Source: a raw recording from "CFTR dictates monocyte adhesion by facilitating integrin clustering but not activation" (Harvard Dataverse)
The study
The authors ask how CFTR, the protein mutated in cystic fibrosis, affects monocyte adhesion and the integrins involved. Integrins are not labelled here, so their state cannot be seen.

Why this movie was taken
It is one of many fields recorded on three experiment days, with or without the chemokine CCL2 and with 0, 10 or 50 µM CFTR inhibitor, to compare monocytes under flow. This field has 10 µM inhibitor (compound and timing not recorded) and no CCL2 (inferred from the folder label). 'Adherence' is the assay name, not a description of each cell. Cell source is not recorded; other folders use human blood monocytes. The paper describes a chamber coated with P-selectin and ICAM-1. Greyscale is transmitted light with DIC-like relief, not fluorescence. The dark band at the bottom appears to be a channel wall. Flow runs right to left (inferred). There are 30 raw frames, 0.1 s apart (inferred), 0 to 2.9 s; 512 x 512 px, about 0.97 µm per pixel (inferred). Shear stress and time since flow began are unknown. Cell density differs between fields, and one short field cannot show a treatment effect. The recording was not chosen for its content and may be uneventful.

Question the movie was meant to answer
How do monocytes treated with CFTR inhibitor, without CCL2, behave on the coated surface under flow, and how much does this vary between cells?

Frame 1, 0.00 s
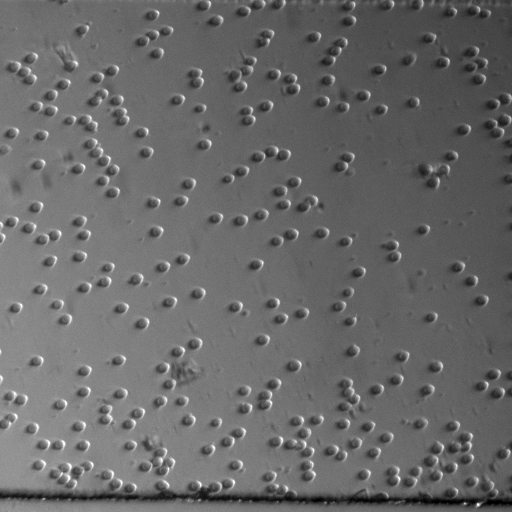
Monocytes here are being tested on a minimal stand-in for inflamed vessel wall: P-selectin to catch them and ICAM-1 to hold them. In known leukocyte biology, PSGL-1 on the cell's microvilli forms fast, short-lived bonds with P-selectin, so flow makes the cell roll as bonds break at its rear and form at its front. Firm arrest needs β2 integrins such as LFA-1 to switch to high affinity and grip ICAM-1, a step CCL2 normally promotes through its receptor CCR2. With CCL2 absent and CFTR inhibited, the movie asks whether individual cells roll, pause, hold or let go.

The surface already carries well over a hundred monocytes, so capture began before recording. Nearly all are compact and rounded, roughly 12 µm across, with no broad lamellipodia, so they have attached or settled without obvious spreading. Many sit alone, while others form pairs, short strings and small clusters, perhaps because bound cells catch passing ones or slow the flow locally; uneven settling could do the same. Sharp, round outlines fit either slow rolling or arrest, so this frame cannot separate the two. Displacement over the next three seconds will.

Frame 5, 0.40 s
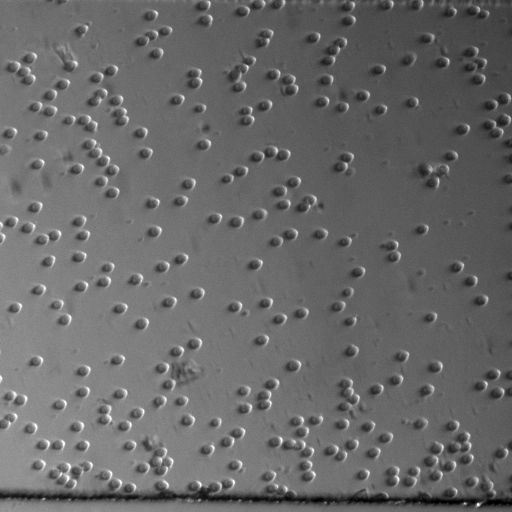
Most monocytes are rolling very slowly or holding, while a few move in sudden steps. Over 0.4 s about four in five cells shift by 1 µm or less, typically 0.5 µm (about 1.3 µm/s), but almost all in the flow direction while debris on the surface stays put. That suggests slow rolling, perhaps mixed with arrest.

A lone cell near the top edge creeps for 0.2 s, lurches about 7 µm downstream between 0.20 and 0.30 s, then almost stops, having gained about 10 µm in all. A lone cell just below mid-field moves about 5 µm in the first 0.2 s, blurring as it goes, then slows and creeps. In the upper cluster, one member closes on its downstream neighbour by about 4 µm within the first 0.1 s and then stops against it; a handful of others advance about 3 to 4 µm.

Such stop-and-go steps fit selectin rolling, in which load-bearing bonds or tethers fail, the cell is swept forward, and new bonds brake it. In neutrophils rolling on P-selectin, breaking a single tether gives just such a forward jump (PMC4928115). Weak, transient integrin contacts could contribute. No cell clearly leaves the surface, and none visibly spreads.

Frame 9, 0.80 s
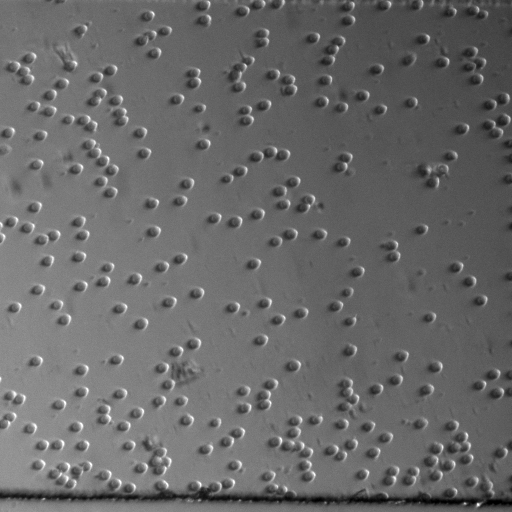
Bond failure remains a matter for individual cells, while most of the population creeps or holds. In the crowd near the channel wall, one monocyte breaks loose, smears with motion at 0.50 s and lands about 7 µm downstream by 0.60 s, then creeps only about 1 µm more. Its immediate neighbours barely move, which argues against a local flow surge. More likely its few load-bearing bonds or tethers gave way and new P-selectin bonds caught it, although it stops beside other cells and contact may have helped.

Smaller advances of about 4 µm occur near the top, where one member of a pair slips forward until it lies alongside its slower partner. Many others gain only about 0.5 to 1 µm, again mostly downstream, which strengthens the case for slow rolling at roughly 1 to 3 µm/s, though some cells may be fully arrested. No established cell clearly detaches or spreads, so attachment outlasts these slips.

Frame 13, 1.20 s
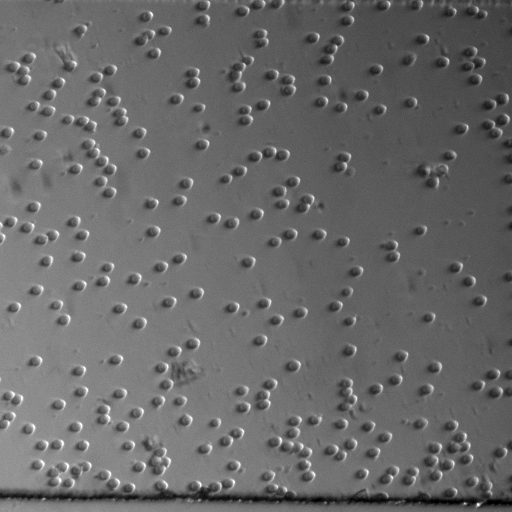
Flow keeps breaking holds cell by cell, and the monocytes are braked again within a fraction of a second. A lone cell near mid-field blurs at 0.90 s and has slowed by 1.00 s, advancing about 5 µm over the interval. Farther downstream, one member of a close pair slips about 2 µm by 0.90 s, then creeps roughly another 3 µm while its partner barely moves. Near the channel wall, a clustered monocyte advances about 7 to 8 µm and stays on the surface.

A fast release followed by a slower creep would fit loss of a load-bearing P-selectin bond, then gradual loading of new bonds or stretching of membrane tethers; neither is visible. The partner's steadiness again points to differences in bonding between cells rather than a flow pulse.

Most others gain only about 0.5 to 1 µm, and some show no measurable movement. Those could be arrested through integrins or simply between selectin steps; 0.4 s is too short to tell. None clearly detaches or spreads.

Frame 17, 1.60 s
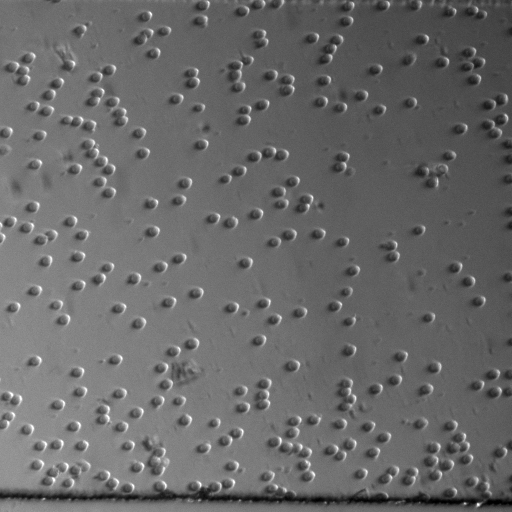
Monocytes are still slipping one at a time on a largely steady surface, as expected if each cell hangs on a few bonds that fail at random. In the lower mid-field, one cell barely moves until 1.40 s, smears at 1.50 s and is sharp again at 1.60 s, about 6 µm downstream, now in line with the two cells beside it. Those two hardly move. New P-selectin bonds probably braked it, though neighbour contact or local shielding from flow could have helped; in so crowded a field, stopping beside others may also be chance.

A cell in a short upstream-to-downstream row advances about 6 µm toward its leading neighbour, and one near the channel wall gains about 5 µm. By 1.60 s, two clustered cells near that wall are smeared, probably mid-slip.

One member of a close pair moves about 3 to 4 µm downstream and slightly across the flow, perhaps pivoting on off-centre bonds or being deflected by its partner. Most others creep 1 µm or less, and none clearly detaches or spreads.

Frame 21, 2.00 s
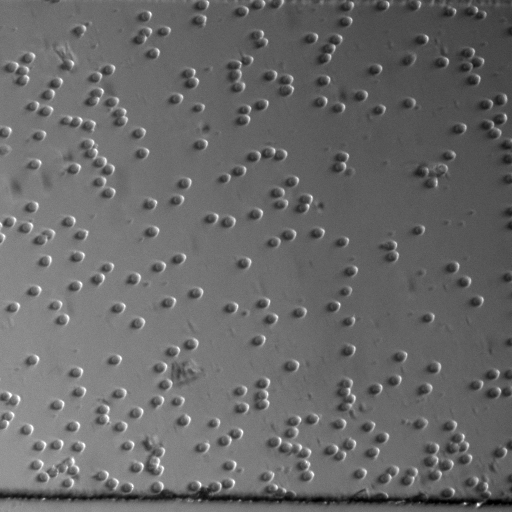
Two slips caught midway at the previous time point now finish, both among clustered monocytes near the channel wall. In the more downstream group, the smeared cell is still blurred at 1.70 s but sharp by 1.80 s, roughly 13 µm from where it was, slightly across the flow and wedged against its neighbours. The other cell tucks between two groupmates, though overlap makes its path uncertain. Neighbours probably deflect or help stop such cells, alongside new P-selectin bonds; contact here is clearer than in earlier slips. Another member of the downstream group advances about 5 to 6 µm at the cluster's edge. It had already gained about 7 and then 6 µm in the two previous intervals, so a bump need not explain it; it is simply holding on less firmly than its groupmates.

In the sparser upstream area, two neighbouring lone cells gain about 4 and 3 µm, both speeding up around 1.80 s, and a third gains about 2 µm, while other cells around them keep their slow pace. The population as a whole does not speed up, so cell-by-cell bond turnover remains likelier than a flow surge. Most cells creep 1 µm or less or hold, with no clear detachment or spreading.

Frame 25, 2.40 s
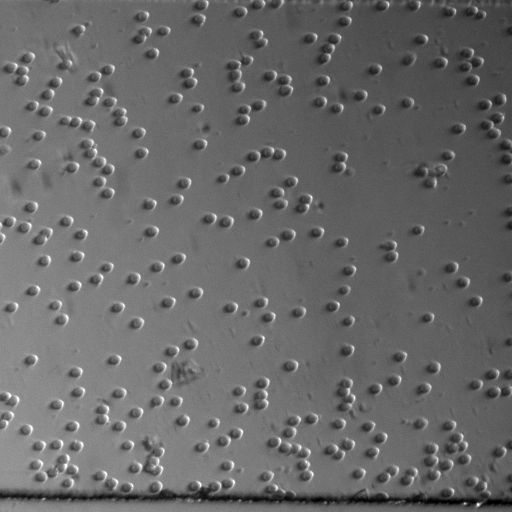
Bond turnover continues, but this interval is quieter: no monocyte takes a slip as long as a cell diameter. The clearest move is in the downstream cluster near the channel wall, where the cell that slipped and wedged there earlier shifts about 6 µm downstream and away from the wall, mostly by 2.20 s, then nearly stops at the cluster's edge. Its oblique path suggests that it rolled around a neighbour, pushed by flow, so contact deflects cells without necessarily trapping them. In the upstream group, the cell that tucked between two groupmates probably keeps working through, since a new outline is appearing on the group's downstream side.

Elsewhere, a lone cell near the top and a member of a loose mid-field pair each advance about 3 µm, without an obvious jump. Several others gain about 2 µm, whereas most move 1 µm or less. This continuous range fits slow rolling, with bonds or tethers yielding a few at a time, but the bonds themselves are not visible. A lull in large slips is expected from random bond failure and need not mean firmer integrin adhesion. No cell clearly detaches or spreads.

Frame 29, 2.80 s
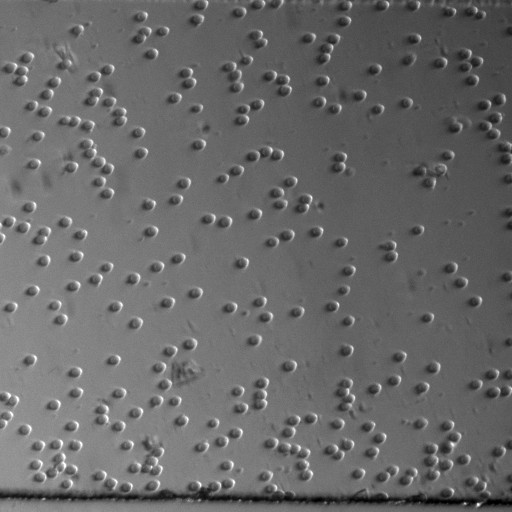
A new monocyte arrives from the stream while bond turnover continues among attached cells. At 2.50 s there is no sign of it; at 2.60 s it sits fairly sharp against the downstream flank of a small upper group, which keeps all its own members, so it paused there briefly, held by those cells or by the coating. It does not stay. At 2.70 s it is a smear leaving the group, and by 2.80 s a blurred ring around a lone cell, having covered roughly 25 µm in 0.2 s, far faster than the surrounding creep. The lone cell has shifted about 3 µm, mostly in the last 0.1 s, perhaps nudged. Whether the newcomer is now captured is not yet clear.

Long slips also resume, as random bond failure predicts. In the upstream cluster near the channel wall, one cell smears at 2.70 s and by 2.80 s overlaps its neighbour roughly 10 µm downstream; the neighbour gives way by about 3 µm, so contact both brakes the slipping cell and loads the one it hits. In another group near that wall, the cell that had tucked between two groupmates has probably emerged on their downstream side, against the cell ahead. A lone cell near the top gains about 6 to 7 µm, more gradually. Most others creep 1 to 2 µm or less or hold, with no clear detachment or spreading.

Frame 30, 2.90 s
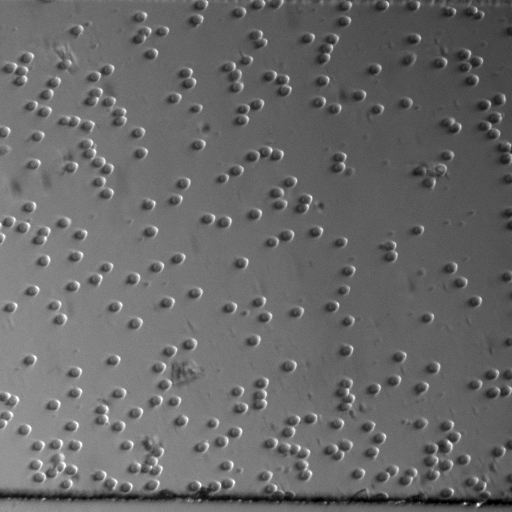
The newcomer has probably been captured, at least for this last frame. The blurred ring is gone, and two sharp monocytes now touch where there was one. The lone cell has moved only about 1 µm, and the other sits just downstream of it on the side away from the wall. The simplest reading is that the newcomer swung around the attached cell and was braked; that it instead pushed this cell forward and took its place is less likely. Human monocytes are known to catch passing ones this way, through L-selectin binding PSGL-1 (PMC6527602); P-selectin on the coating could also have done it.

In the upstream cluster near the channel wall, the cell that slipped and the neighbour it struck now lie almost on top of each other, as if one has ridden up on the other. In the downstream cluster, one cell smears after advancing about 2 to 3 µm, so the recording ends mid-slip.

Across 2.9 s, nearly all monocytes crept downstream, by about 5 µm in the typical cell, while a minority slipped and were caught again and only about one in sixteen moved less than 1 µm. No cell clearly detached or spread. That fits slow P-selectin rolling with few arrested cells, but cannot reveal integrin state or an inhibitor effect.

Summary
Flow pushes monocytes along a P-selectin and ICAM-1 coating. In known leukocyte biology, fast PSGL-1–P-selectin bonds break at the rear and form at the front, so cells roll, while activated β2 integrins on ICAM-1 give firm arrest. About 250 compact cells were already attached at 0.00 s. Nearly all then crept downstream, usually by 1 µm or less per 0.4 s; few truly held.

A minority slipped about 5 to 13 µm, often in 0.1 to 0.2 s, and were braked again: near the top at 0.2–0.3 s, and near the channel wall at 0.5–0.6, 1.6–1.8 and 2.7–2.8 s. Neighbours usually kept their pace and the population never sped up together, which favours local bond or tether failure over a flow surge. In clusters, contact deflected or probably helped stop slipping cells, and one struck neighbour was itself moved. Around 2.4 s large slips paused. At 2.6 s a newcomer paused against a small group, moved on, and by 2.9 s appeared captured beside another attached cell. No established cell clearly detached or spread.

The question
The movie answers this partly. These inhibitor-exposed monocytes stay attached without CCL2, but mostly by slow rolling, and they vary widely. Of 251 cells followed from 0.00 to 2.90 s, 16 moved under 1 µm, 7 moved 1 to 2 µm, 167 moved 2 to 7 µm, 50 moved 7 to 13 µm and 11 moved 13 to 23 µm. The median was about 5 µm (1.8 µm/s). The 0.00, 0.80, 1.60, 2.40 and 2.90 s frames show this spread, and the 0.5–0.6 and 1.7–1.8 s frames show the slips. The few near-stationary cells may be integrin-arrested or strongly selectin-bound, and 2.9 s cannot separate these.

Other fields of the same day help with the reading. In one field with CCL2 and the same inhibitor dose, about three-quarters of cells moved under 1 µm, so arrest looks clearly different from what is seen here. Two untreated fields without CCL2 also mostly crept (medians about 8 µm), and two more inhibitor fields without CCL2 gave about 7 and 9 µm. Fields therefore differ as much within a treatment as between treatments, cell density differs too, and integrins are unlabelled, so these movies cannot show whether CFTR inhibition changed adhesion.

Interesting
First, the newcomer stopped briefly against one group and then against an attached monocyte (2.6–2.9 s). Human monocytes can capture each other through L-selectin and PSGL-1 (PMC6527602). I am confident of the arrival, but unsure of the mechanism or how long it holds. Longer, faster recordings with L-selectin-blocking antibody would test it.

Second, touching or nearby cells moved very differently, including pairs in which one slipped while its partner barely moved (0.8, 1.2 s). I am confident of the difference. It could reflect PSGL-1 or integrin activity, cell subset, or patchy coating. Tracking successive cells over the same spots, then staining for PSGL-1 and active β2 integrin, would separate cell from surface.

Third, some slips ended in slow creep rather than a dead stop (0.1–0.4 and 0.9–1.2 s). New bonds may be loading, or membrane tethers stretching; in neutrophils on P-selectin, tethers bear load and their breakage makes the cell jump (PMC4928115). I am fairly sure of the pattern, but the cause here is a guess. High-speed imaging of membrane-labelled cells at several shear stresses could reveal tethers.

